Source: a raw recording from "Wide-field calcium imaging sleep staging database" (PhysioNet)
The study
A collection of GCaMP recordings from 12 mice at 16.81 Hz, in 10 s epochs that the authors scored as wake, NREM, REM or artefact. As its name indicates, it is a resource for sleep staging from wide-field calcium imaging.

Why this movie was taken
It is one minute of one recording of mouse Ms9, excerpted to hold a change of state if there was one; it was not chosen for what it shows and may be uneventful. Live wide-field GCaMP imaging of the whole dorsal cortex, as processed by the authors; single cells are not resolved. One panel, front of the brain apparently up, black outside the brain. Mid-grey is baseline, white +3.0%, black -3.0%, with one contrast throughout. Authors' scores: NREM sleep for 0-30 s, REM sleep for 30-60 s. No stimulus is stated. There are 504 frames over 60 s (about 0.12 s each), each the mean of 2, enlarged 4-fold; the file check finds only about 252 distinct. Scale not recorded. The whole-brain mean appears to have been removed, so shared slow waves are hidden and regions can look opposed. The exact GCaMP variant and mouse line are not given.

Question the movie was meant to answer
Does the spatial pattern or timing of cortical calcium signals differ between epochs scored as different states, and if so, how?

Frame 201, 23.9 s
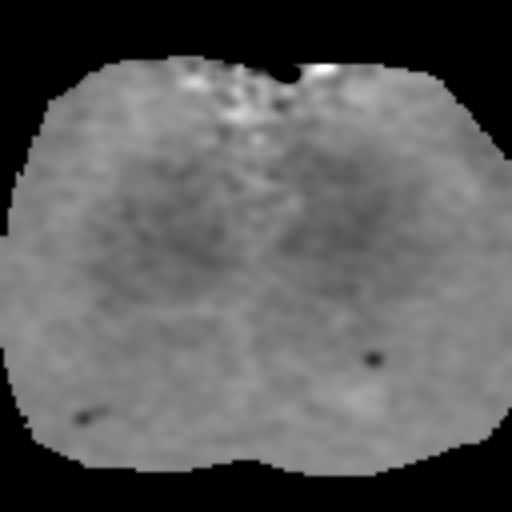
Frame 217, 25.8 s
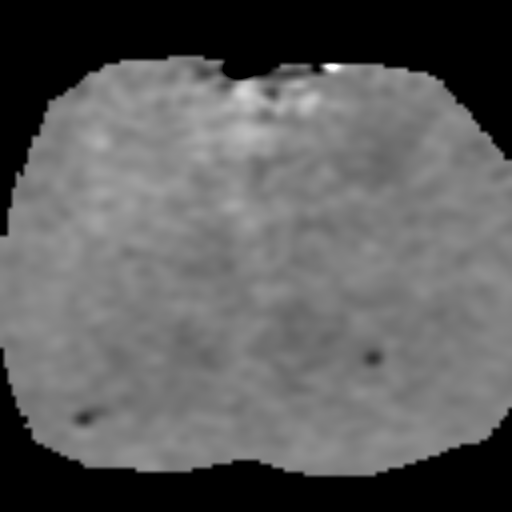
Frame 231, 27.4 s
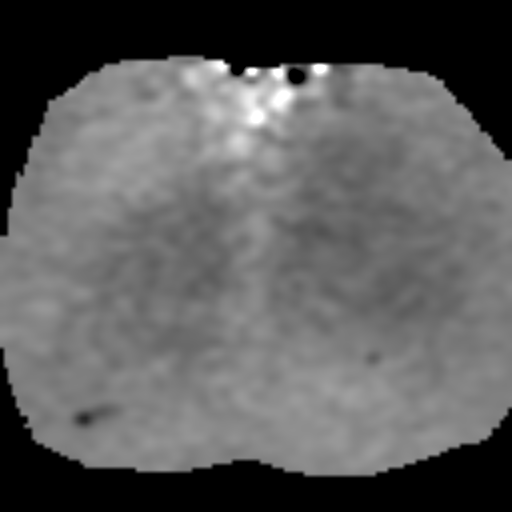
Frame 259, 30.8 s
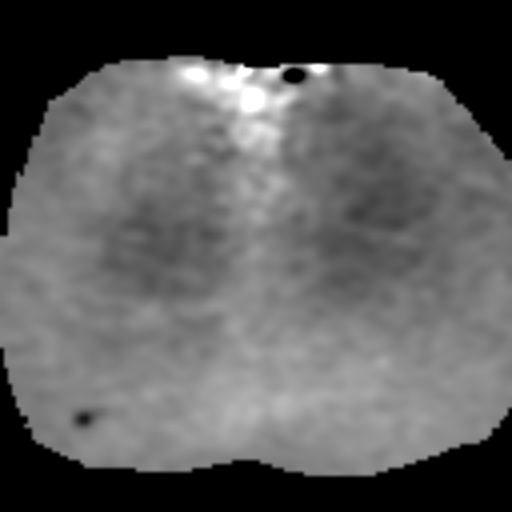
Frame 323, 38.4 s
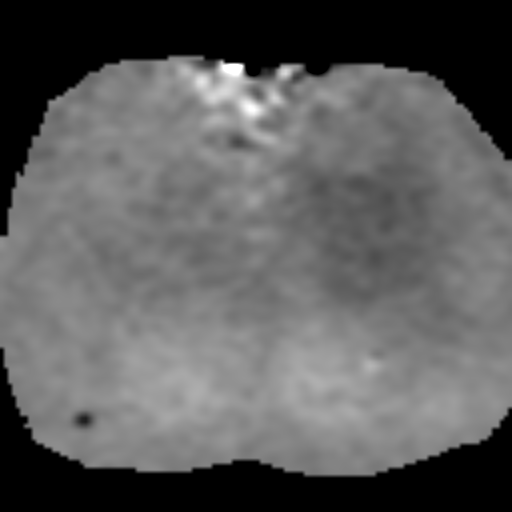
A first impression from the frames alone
Probable vessels switch sign near 40 s, about ten seconds after the scored NREM-REM boundary, and may reveal the removed whole-brain signal. Seen: the midline and one fine branch are faintly brighter than neighbouring cortex during the NREM central lulls (branch at 18.7-23.9 s), and the midline stays bright through the first REM pattern (30.8-38.4 s). Both are dark at 41.3 s and 44.4-46.2 s, when the back rim is also low, and they fade by 48.7 s. The flip coincides with the roughly one-second loss of the posterior bias at 40.4-41.9 s, not with the 30 s score. Known: vessels hold no GCaMP neurons, and blood absorbs light. Inference: if the brain-wide mean was subtracted, vessels act as a negative copy of it. Their flip could mark a shared calcium rise near 40 s, or a dilation lagging REM onset. Either would place a second, hidden step inside the scored REM.

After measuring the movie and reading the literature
Vessels turn darker than cortex during REM
In one sleeping mouse, faint blood-vessel lines over the cortex went from lighter to darker than the tissue beside them about ten seconds into scored REM sleep, but the drift began near the REM boundary and the same branch also inverts in sessions without REM, so this is more likely vessel contrast, image processing and known blood-volume change than a hidden second step.

The change is real in this movie. Fine-scale variance is dominated by the midline sinus with one left branch, and the branch recurs in 2 of 2 other sessions of the mouse. Against neighbouring cortex the sinus goes from about +0.2-0.35% to -0.69% and the branch from +0.33 to -0.47% at 44-46 s; 0 of 13 sham lines changes as much as the sinus.

The timing was over-read. The decline starts at about 32 s (interval 30-35 s), next to the scored REM boundary, and bottoms near 45 s. Crossing zero near 38-40 s has little meaning because the zero is set by processing. What steps at about 39-41 s is cortex: central areas rise by 0.6-0.9% while posterior cortex, rim and vessels fall.

The cause is not shown. The tests needed, an unregressed mean, haemoglobin channels and EEG over many transitions, cannot be run here. The best reading is that vessels carry less of the calcium signal than their flanks. Vessel-on-flank slopes fall below a tissue sham in 6 of 6 vessel-sessions, though near zero in only 2 of 6. Branch contrast runs opposite to central activity within 0.4 s in 3 of 3 sessions. The midline is less regular, and the branch follows posterior cortex by 0.8-0.95 s in two sessions, which suits blood flow.

Processing could produce part of it. The frame mean is pinned near zero, so a central rise forces other areas down, and the offset seen in rim and vessels need not be a brain-wide event. Display scaling is fixed within the movie; frame averaging and the one-minute excerpt would not create a vessel-shaped pattern, but the excerpt gives only one transition. Movement is not excluded: spot dipoles follow the contrast (86-91%), but spot-free patches do nearly as well, so that gauge fails its control.

Nor is it specific to REM. The branch changes sign in 2 of 2 sessions of this mouse scored only NREM and wake. The 1 other NREM-REM movie shows a later midline fall, and the 1 readable REM-wake movie the opposite change, with less certain anatomy.

Vascular change at REM is known: haemoglobin climbs from NREM into REM and collapses on waking (PMC7758068), and arteries dilate from before REM (PMC9941497). A related calcium study regresses the global signal and masks large vessels (PMC9653484). The source paper could not be found. This is a useful caution about vessels in mean-removed calcium movies, not evidence of a hidden REM stage.

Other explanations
1. Haemodynamics alone, about 18%. For: ramp starts at 30-34.5 s and lasts about 13 s; HbT is known to rise from NREM to REM and reverse on waking; Ms1_fc8 changes the opposite way after REM-wake; 0.8-0.95 s posterior lag. Against: 0.12-0.36 s lag to central; contrast near zero by 50 s with REM still scored; sign changes without REM.
2. Removed brain-wide calcium rise near 40 s as sole cause, about 10%. For: midline and rim r 0.94 in main. Against: 0.49 and 0.32 in fc4 and fc1; ramp begins earlier; right edge moves +0.13; zero mean forces other areas down when the centre rises; delta-band midline-branch r no larger in NREM than REM (0.41, 0.38).
3. Displacement or focus, about 9%; not excluded. For: four spot-dipole series explain 86% (midline) and 91% (branch) of contrast, above shift nulls (95th centile 77%, 80%); detrended 45-46% against 18-19%. Against: spot-free patches do about as well (71-76%; detrended 31-49%), and dipoles also explain central cortex (81%), so the measure reads calcium gradients and cannot isolate movement; vessel profiles are centred.
4. Noise, under 1%: 0 of 13 shams.

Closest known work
Nearest: PMC7758068 (opened, passages), Turner 2020. Same: slow vascular change from NREM into REM (HbT 45 to 75 uM; arterioles about 20% to 40% dilation after about a minute), reversed within seconds on waking. Differs: measured haemoglobin and diameter, not vessel contrast in mean-removed calcium data.
PMC9941497 (opened, passages), Bojarskaite 2023: arterial dilation starts in the intermediate state before REM, peaks in REM and lasts through it. Differs: two-photon diameters.
PMC9653484 (opened, passages), Wang 2022: wide-field calcium in sleep; occipital activation rises before and dominates REM; global signal regressed out, large vessels masked. Differs: passages read do not describe vessel inversion.
PMC11177117 (opened, passages): green fluorescence darkens as haemoglobin rises and is corrected. Not sleep.
Left as new: only the detail of this vessel inversion and its timing in one mouse, of no established biological meaning.

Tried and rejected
Delta-band vessel signal as a trace of hidden slow waves: no state difference. Ramp against step: ramp alone R2 0.83 and 0.81, step alone 0.72 and 0.76, both 0.84 and 0.83. Central plus posterior activity explains 88% and 84% of contrast at 12-46 s, and adding ramp or step gains 2-4 points, so slow trends alone do not separate causes. Residual midline-rim r 0.93 and contrast-on-flank slopes are partly built in; direct vessel-on-flank slopes with a sham were used. Spot dipoles as a motion gauge: failed its control. High-pass maps of Ms1, Ms2, Ms3 gave no clean vessel tree. Ms2 side shams also drift, -0.16 to +0.16%. The zero of processed contrast is arbitrary, so the moment of sign change means little (inference).

